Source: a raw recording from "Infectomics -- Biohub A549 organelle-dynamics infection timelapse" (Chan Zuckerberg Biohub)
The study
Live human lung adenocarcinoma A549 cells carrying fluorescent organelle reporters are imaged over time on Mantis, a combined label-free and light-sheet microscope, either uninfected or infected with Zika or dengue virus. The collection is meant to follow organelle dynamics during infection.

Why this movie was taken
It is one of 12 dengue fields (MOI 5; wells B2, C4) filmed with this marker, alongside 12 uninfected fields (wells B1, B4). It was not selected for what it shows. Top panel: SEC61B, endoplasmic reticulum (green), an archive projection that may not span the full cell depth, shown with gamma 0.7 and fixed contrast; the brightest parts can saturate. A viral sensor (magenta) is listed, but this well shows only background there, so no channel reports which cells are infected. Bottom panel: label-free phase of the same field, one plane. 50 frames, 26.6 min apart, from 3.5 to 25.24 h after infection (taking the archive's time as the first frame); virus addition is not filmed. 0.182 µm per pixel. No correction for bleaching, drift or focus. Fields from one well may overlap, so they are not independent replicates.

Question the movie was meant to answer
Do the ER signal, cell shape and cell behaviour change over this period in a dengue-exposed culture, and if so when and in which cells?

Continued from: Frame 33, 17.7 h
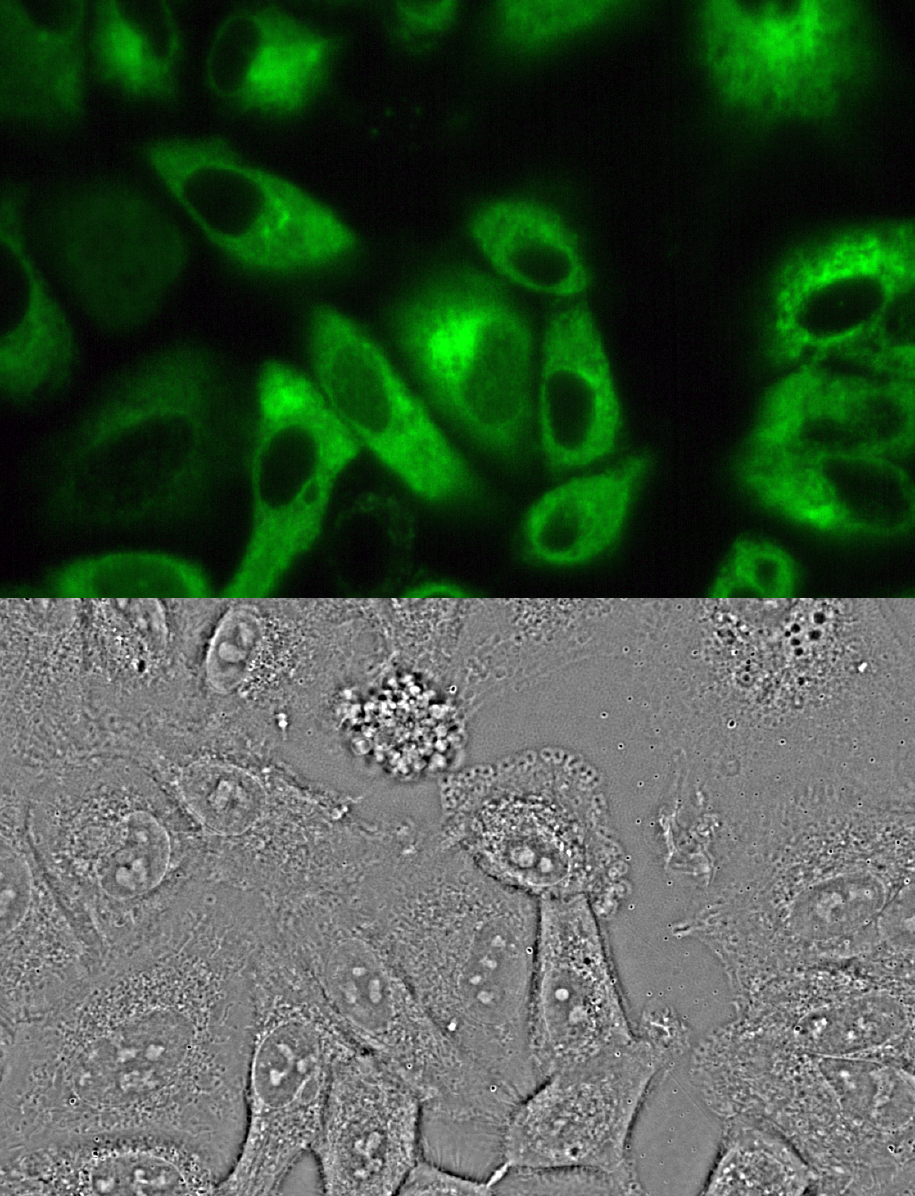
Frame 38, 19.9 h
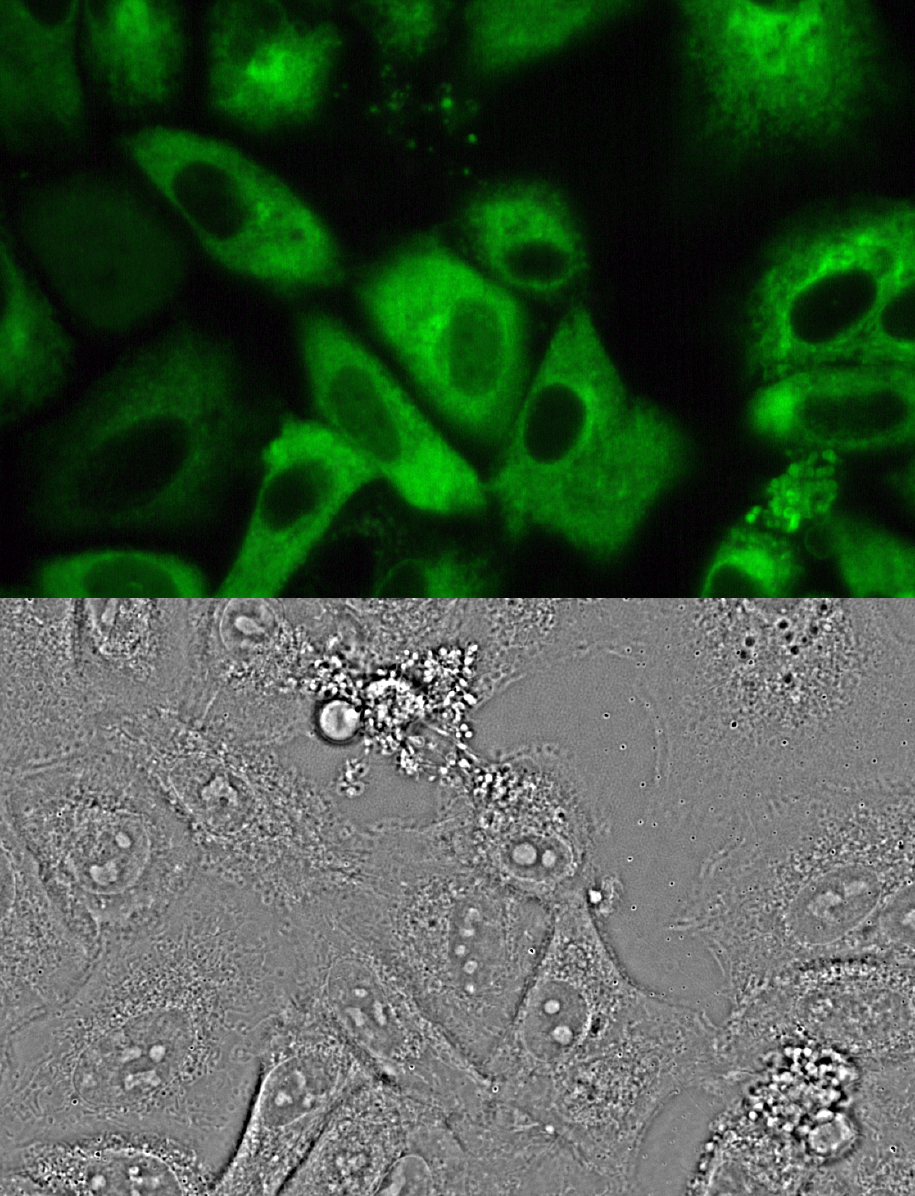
A second cell dies while a long-lived ER accumulation disperses. In the cluster across the gap, the lowest of three stacked cells is still spread, with an ER-rimmed nucleus, at 19.0 h. By 19.5 h it is a mass of SEC61B-containing blebs, an abruptness that again suggests apoptosis. It had gathered dense ER beside its nucleus until 14.1 h and again at 17.3–17.7 h, but that had spread out by 18.1 h, so its ER looked ordinary in the last hour. The middle cell of the stack has held a similar patch since 17.3 h and survives. Dengue may contribute, but two deaths without infection status cannot establish that.

The first dead cell breaks up by 19.9 h beside a swollen round body, perhaps as membrane integrity fails. Its SEC61B puncta return, so their near-absence at 17.7 h probably reflected focus rather than loss.

The first mitotic daughter keeps its cap through 19.0 h, then loses most of it by 19.5 h as its nucleus regains a full oval. That linked change suggests real repositioning, and argues against a permanently fixed viral compartment. Its sister's ER has meanwhile collected at the far end of that cell.

The newer daughter flattens against its neighbour; ER probably overlaps its nucleus, which phase still suggests is present.

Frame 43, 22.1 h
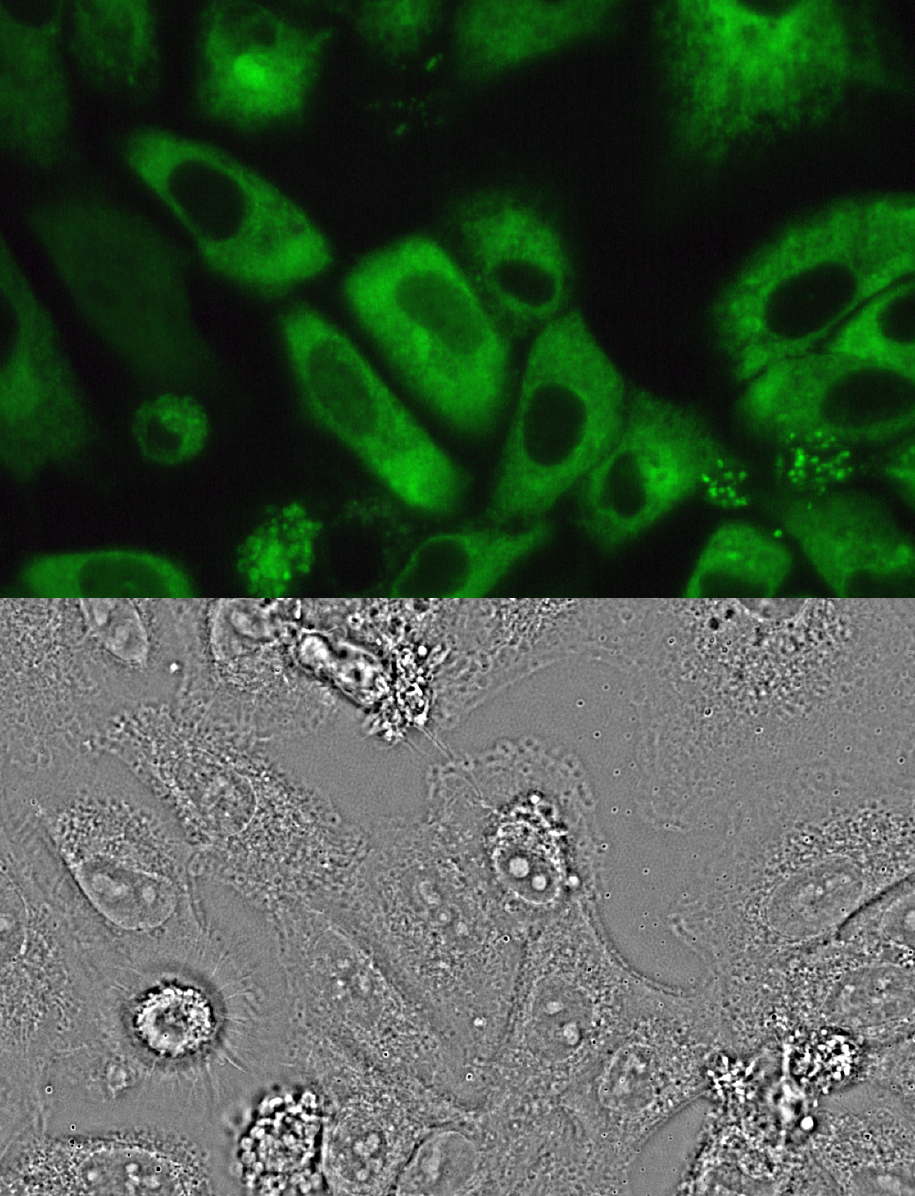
Cell loss continues, and no sudden ER change announces either collapse. The large, dim cell at the lower left is spread, with an ER-rimmed nucleus, at 20.8 h. By 21.2 h it is a small ball tethered by retraction fibres, edged with small SEC61B-containing blebs, its ER compacted around one hollow. Mitotic rounding is usually smoother, and it is still shrinking and rough-surfaced 53 min later without dividing, so death is more likely. The elongated cell beside it remains spread at 21.7 h and is a mass of SEC61B-containing blebs by 22.1 h, probably apoptotic.

A third cell may be under stress: the small one at the top of the central cluster has drawn in its broad lamella, with large phase-dark pockets around its nucleus at 20.8–21.2 h that are mostly gone by 22.1 h. Its nucleus and nucleoli stay intact.

That makes three likely apoptoses and one probable death since 17.7 h. The late clustering fits dengue damage. Three uninfected fields filmed in the same way show no such cluster, so imaging damage alone is less likely, but they share one well and local stress remains possible.

The second dead cell scatters into SEC61B-positive fragments, some touching the newer daughter; uptake is not shown. That daughter's ER-poor nucleus emerges from 21.2 h beside denser ER, confirming that it was hidden rather than lost.

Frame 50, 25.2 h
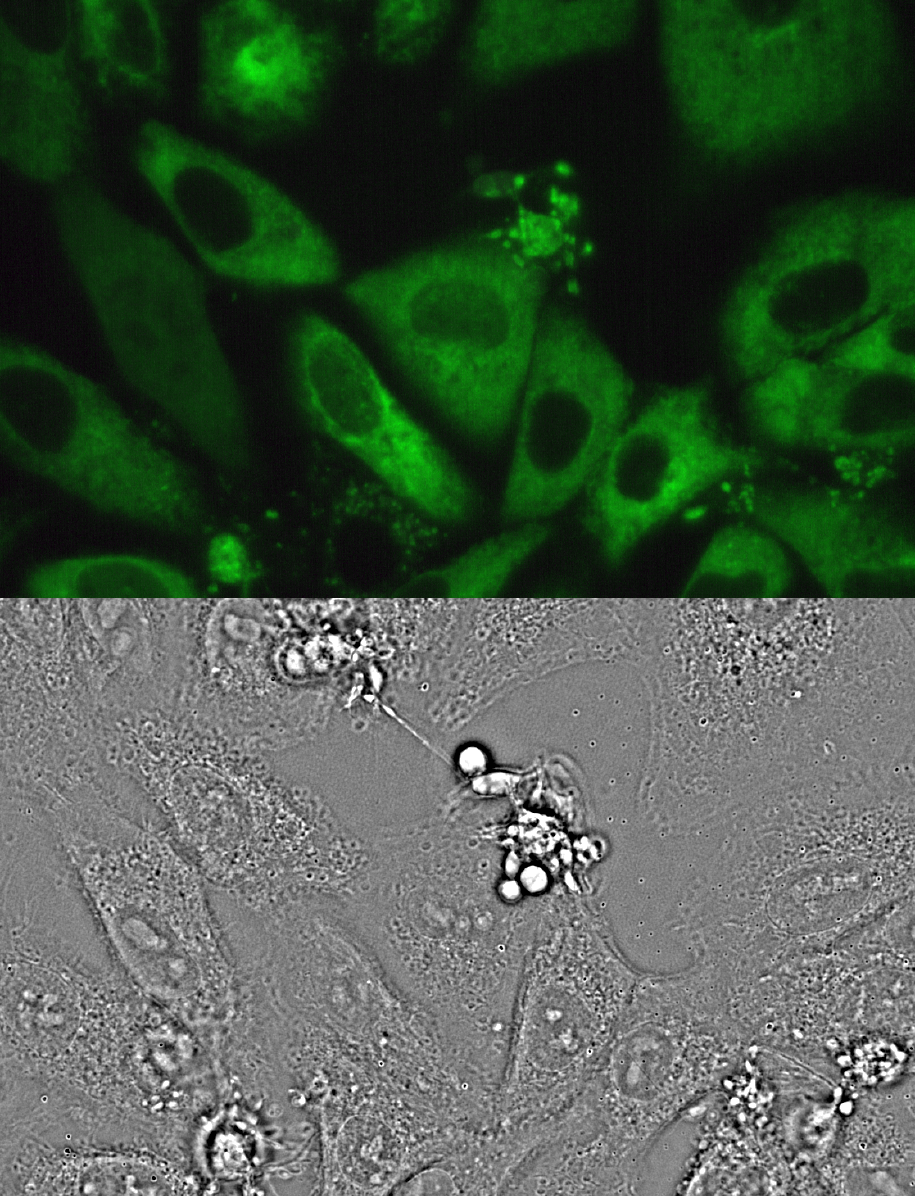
Death continues, now in the small cell at the top of the central cluster that had earlier drawn in its edges. At 23.0 h it is compact but still has an ER-rimmed nucleus and clear nucleoli; by 23.5 h it is a blebbed mass, again probably apoptotic. It then breaks into SEC61B-rich fragments and swollen, SEC61B-poor spheres, probably blebs losing membrane integrity. The lower-left ball blebs heavily by 23.0 h, then swells and loses most SEC61B without dividing, making mitosis very unlikely. That makes five probable deaths since 17.3 h.

Survivors reshape. The central cell broadens into a triangle beside the new corpse. Its dimmer SEC61B fits thinner spreading or bleaching, and uninfected fields dim about as much over the same hours. The left-edge cell extends ER into vacated ground. A dim cell near older debris still shows puncta around its nucleus, some brighter now; it has carried them since 3.5 h, so they need not be engulfed fragments.

Beside the central cell, its sister's ER leaves the far end and becomes denser and strand-like next to the nucleus from 24.4 h. Dengue remodelling is possible, but this cell gathered and released ER earlier, and focus varies. The movie shows late deaths and reversible ER rearrangement; attributing either to dengue in a given cell needs its infection status.

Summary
These A549 cells carry their ER as one continuous SEC61B-marked membrane system that follows nuclear position, migration and division. Dengue translates, replicates and buds there, so infection could reshape it. From 3.5 to 7.5 h, cells mainly moved and reshaped, with ER trailing ruffled leading edges. The large central cell rounded by 8.8 h, its ER excluded from the chromosome region, and was two daughters by 9.3 h. Two more cells had divided by 16.4 and 17.3 h, and a third probably did at the field edge by 17.7 h. Dense ER beside the nucleus formed and dispersed repeatedly: in the central cell from 3.5 to 7.0 h, in one daughter from 11.5 to 19.0 h, and in two cells across the gap until 14.1 h and again from 17.3 h. Probably centrosome-directed transport and actomyosin gather and release it. Five probable deaths followed, first evident at 17.7, 19.5, 21.2, 22.1 and 23.5 h, mostly as abrupt, apoptosis-like blebbing. Most surviving cells stayed spread, with ER-rimmed nuclei.

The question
The movie answers this partly. ER layout, shape and behaviour did change, in identifiable cells. Frames at 8.8–9.3 h show division; 11.9–14.6 h and 17.3–19.5 h show accumulations and their dispersal; 17.3–23.5 h show the deaths. No lasting ER change spread through the survivors. Three uninfected fields from well B1 separate these changes. Their SEC61B dimmed to 61–71% of its starting level, against 70% here, so dimming is not a dengue effect. Newly divided uninfected daughters also gathered dense ER against dented nuclei for hours, so such caps are not specific to infection either. Those fields showed no late run of deaths, whereas a sensor-carrying dengue field in well C4 also lost cells late, after the sensor had entered most labelled nuclei by about 11 h. The deaths are therefore the strongest candidate for a dengue effect. The uninfected fields share one well, and no cell here has a known infection status, so no single death can be assigned to virus.

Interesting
1. In one daughter, a dense ER cap accompanied a notched, narrowed nucleus, and both relaxed by 19.5 h. A centrosomal organelle cluster may press on the nucleus. The association is clear in this cell; the cause is uncertain. Label centrosomes, microtubules and lamina, then acutely depolymerise microtubules: Zika ER compartments keep converging on the nucleus without them (PMC10754076), so dispersal would favour ordinary transport.

2. Its sister kept more even ER at 11.9 h, gathered ER behind its nucleus at 14.6 h, then at its far end, and showed dense strands beside the nucleus from 24.4 h. Sisters may differ in polarity, or in inherited or later viral load. Confidence is low, from one pair and with varying focus. Track many sister pairs in three dimensions, then stain for dsRNA and NS3 in infected and uninfected wells.

3. The deaths lacked a shared ER warning: the first cell was punctate from 3.5 h, the second had twice gathered and released perinuclear ER, and the last drew in its edges two hours before blebbing. Some victims were neighbours, perhaps reflecting prior damage or local signals. Confidence in spatial clustering is low. Combine a caspase reporter, infection readout and spatial statistics with a light-dose control.

